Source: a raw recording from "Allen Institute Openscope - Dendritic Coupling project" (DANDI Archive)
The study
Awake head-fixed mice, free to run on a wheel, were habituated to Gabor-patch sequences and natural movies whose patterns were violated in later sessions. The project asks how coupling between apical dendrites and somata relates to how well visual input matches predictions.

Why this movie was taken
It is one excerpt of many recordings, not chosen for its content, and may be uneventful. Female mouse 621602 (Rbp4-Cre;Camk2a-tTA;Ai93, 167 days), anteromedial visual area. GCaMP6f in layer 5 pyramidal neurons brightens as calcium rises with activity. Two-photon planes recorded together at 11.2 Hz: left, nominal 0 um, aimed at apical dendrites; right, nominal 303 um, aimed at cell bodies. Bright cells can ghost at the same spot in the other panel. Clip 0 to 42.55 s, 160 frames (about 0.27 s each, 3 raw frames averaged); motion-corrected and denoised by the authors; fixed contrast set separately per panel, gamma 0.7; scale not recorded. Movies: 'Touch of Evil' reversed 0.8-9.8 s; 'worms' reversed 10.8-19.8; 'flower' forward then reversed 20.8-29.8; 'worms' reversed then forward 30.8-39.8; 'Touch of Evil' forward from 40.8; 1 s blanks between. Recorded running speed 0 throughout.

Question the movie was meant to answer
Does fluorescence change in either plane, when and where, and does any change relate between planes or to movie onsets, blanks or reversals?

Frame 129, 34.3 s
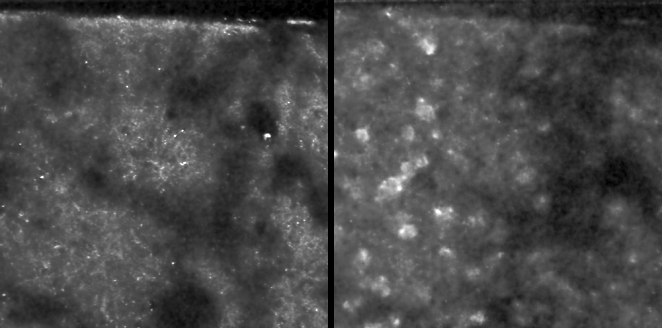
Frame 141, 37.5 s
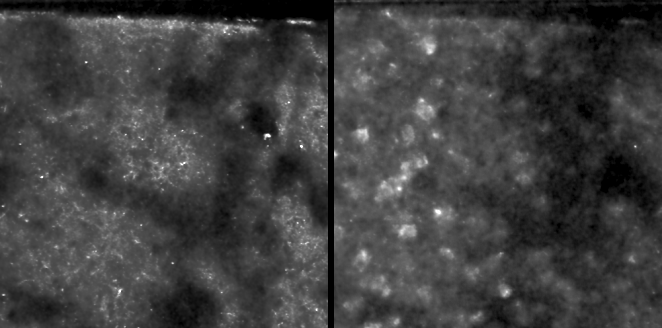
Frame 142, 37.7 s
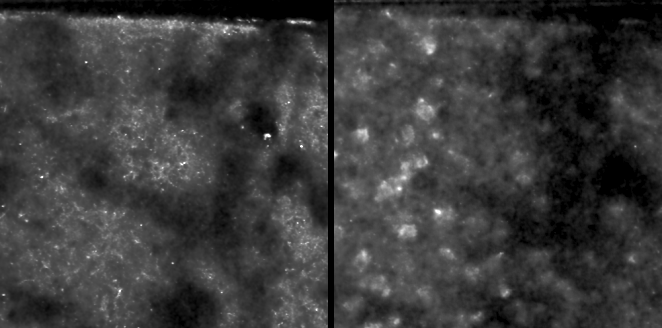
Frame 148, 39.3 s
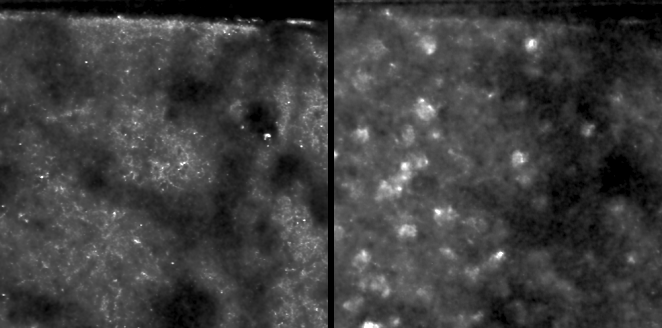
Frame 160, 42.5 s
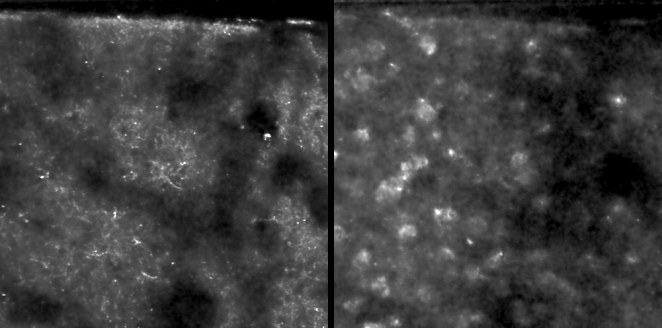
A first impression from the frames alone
Soma and tuft dissociate in opposite directions within about three seconds. Seen: at 39.3-39.6 s the candidate parent is bright while only two branches rise weakly. From 40.4 s the curved branches emerge faintly, and in the final frame several brighten while the candidate parent stays at its small point-and-tail appearance. Inference: the first could be somatic firing with weak tuft invasion, the second a tuft event leading or bypassing the soma, which is the coupling this project asks about. Slow focus change, a different parent or the clip cut-off could also explain it.

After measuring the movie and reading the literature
Early dendrite glow probably comes from denoising
The dendrites that seemed to light up for two seconds while their presumed cell body stayed quiet most likely show a faint pre-echo of a burst just starting as the clip ends, apparently added by processing; the earlier bright-cell, weak-dendrite moment is real but of a known kind.

What could not be tested comes first: there is no un-denoised copy, no frame after the clip end, no named denoiser, and no tracing from cell to tuft.

The question was whether a layer 5 cell and its apical tuft parted ways twice in three seconds. The first half is in the pixels, once. At 39.3-39.6 s the slender candidate rises +126 units while 3 of 6 branches rise +24 to +87 and 3 of 6 do not move; in 2 of 2 large events all six rise. If candidate and tuft are one neuron, this is a somatic event that faded on its way up, as described for V1, where about 40% of somatic transients attenuate before the tuft (PMC6974354). An edge cell that fires at the same moment is a serious alternative parent or contributor.

The second half is probably not biology. From 40.1 s all six branches sit on a faint flat plateau until a jump in the last frame, while the candidate decays from its earlier event. A similar plateau precedes the event at 24.1 s, where the candidate is almost quiet and then fires: one clean precedent. The approach to the other large event is mixed with a smaller one.

Across six movies, 331 of 480 isolated events carry such a pedestal beforehand against 103 of 480 random triggers, and 386 of 480 against 117 of 480 afterwards. Many share bursts and are not independent. Median edges lie 9.0-9.9 averaged frames before and 9.0-9.8 after, in 12 of 12 planes, though faint in one. The width is constant in frames, 2.4-2.6 s at 11.2 Hz and 3.0-3.1 s at 9.5 Hz; frame rate is confounded with mouse. Averaging three raw frames for this movie cannot create it: a simulated transient shows nothing beforehand. Excerpting did create the apparent dissociation, by cutting the clip just as the event began. The leading suspect is the authors' denoising; the mechanism is inferred. Published work says such networks use past and future frames and can be biased (PMC10555843).

Against this reading: of 559 plateau-like steps, 213 were followed by a strong event 8-11 frames later, but 218 had none within 20 frames, so a step alone proves nothing. Also, 149 of 480 events lack a clear pedestal, and static contrast rises briefly at 41-42 s before returning. In the last frame the candidate gains +11 against noise of 6.9, so whether the cell joins is unknown.

Verdict: limb one is a likely example of a known kind, parent unproven; limb two is most likely a pre-echo, 85%. In these six files, faint activity within about 30 raw frames of a strong event is unsafe evidence for order or coupling.

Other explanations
- Real slow tuft activity preceding or bypassing the soma, about 8%. For: 6 of 6 branches rise about 2.4 s before f160 while the candidate falls; 218 of 559 similar steps lead to no strong event within 20 frames. Against: same lead before f90, where the candidate then fired; general +/-9.5 frame edges; flat shape and f160 jump.
- Focus or z shift, about 4%. For: static contrast up by as much as 10% at f157. Against: back to 17.6 at f160 when branches are brightest; 0.05 px shift.
- Real slow neural build-up around bursts producing the pedestal in general, about 3% (included as a rival to the processing account). For: rate and mouse are confounded. Against: near-symmetric edges, abrupt trailing drop, the same frame width in 12 of 12 planes, three mice and both compartments.
- Wrong parent or mixed cells for limb 1, about 40%. For: edge cell (367,326) also fires at f148 (+199) and f55 (+195), 2 of 2 occasions when b2/b3/b5 exceed the rest. Against: it fires at f12 (+139) with b2 and b3 silent; its whole-clip correlation with the tuft is 0.64 against 0.84 for the candidate.
- Crosstalk: right spots (469,241) and (449,215) are probably ghosts of b3 and b2; left spot (167,255) shares the candidate's position and could add a few units, including at f160. It cannot make limb 1, when that left spot is nearly silent.
- Noise for limb 1: rejected, +60 to +87 against single-digit fluctuation.

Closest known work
- Nearest for limb 1: PMC6974354 (Francioni 2019, opened by passages). Same: L5 soma and tuft calcium in awake mouse visual cortex; about 40% of somatic transients attenuate before the tuft; about 3% of tuft events are branch-specific; 1.4% of tuft events lack a somatic event. Differs: V1, GCaMP6s, identified neurons. Nothing biological is left as new.
- Nearest for limb 2: PMC10555843 (SUPPORT, opened by passages). Same: DeepInterpolation and DeepCAD-RT predict a frame from past and future frames and become biased when imaging is not faster than the dynamics. Differs: voltage imaging, and the passages read do not show a fixed-width pedestal. What is left: the measured pedestal in these particular files.
- PMC11519979 (DeepVID v2, opened by passages): many input frames over-smooth traces; voltage imaging.
- PMC12552699 (FAST, opened by passages): blind-spot methods reconstruct a frame from neighbours; over-smoothing.
- PMC8833814 (DeepInterpolation): could not be opened.
- PMC10860604 (opened by passages): related project, no same-cell data.
- PMC13537764 (abstract only): tuft and soma encoding differ in frontal L5.

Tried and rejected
- My earlier claim that the plateau precedes both full events with the candidate low: narrowed to one clean case (f90), because f54 activity contaminates the approach to f59.
- My earlier 93% for limb 2: lowered to 85% after the forward test left 218 of 559 steps without a strong event within 20 frames, and because rate is confounded with mouse.
- Our own 3-frame averaging as the cause: a synthetic sharp transient averaged by 3 shows 0.000 at all 12 preceding frames.
- Focus or drift: does not follow the branches.
- First event-average script failed because its window ran past the clip end.
- Soma rise in f160: +11 against SD 6.9, no conclusion.
- Edge cell as sole parent: fires at f12 without b2/b3.
- One-frame candidate lag (f149 against f148; f60 against f59; both f91): too small after averaging to interpret.
- Same cell on other days: fields not matched.
- Searches for a named report of this pedestal: none found.

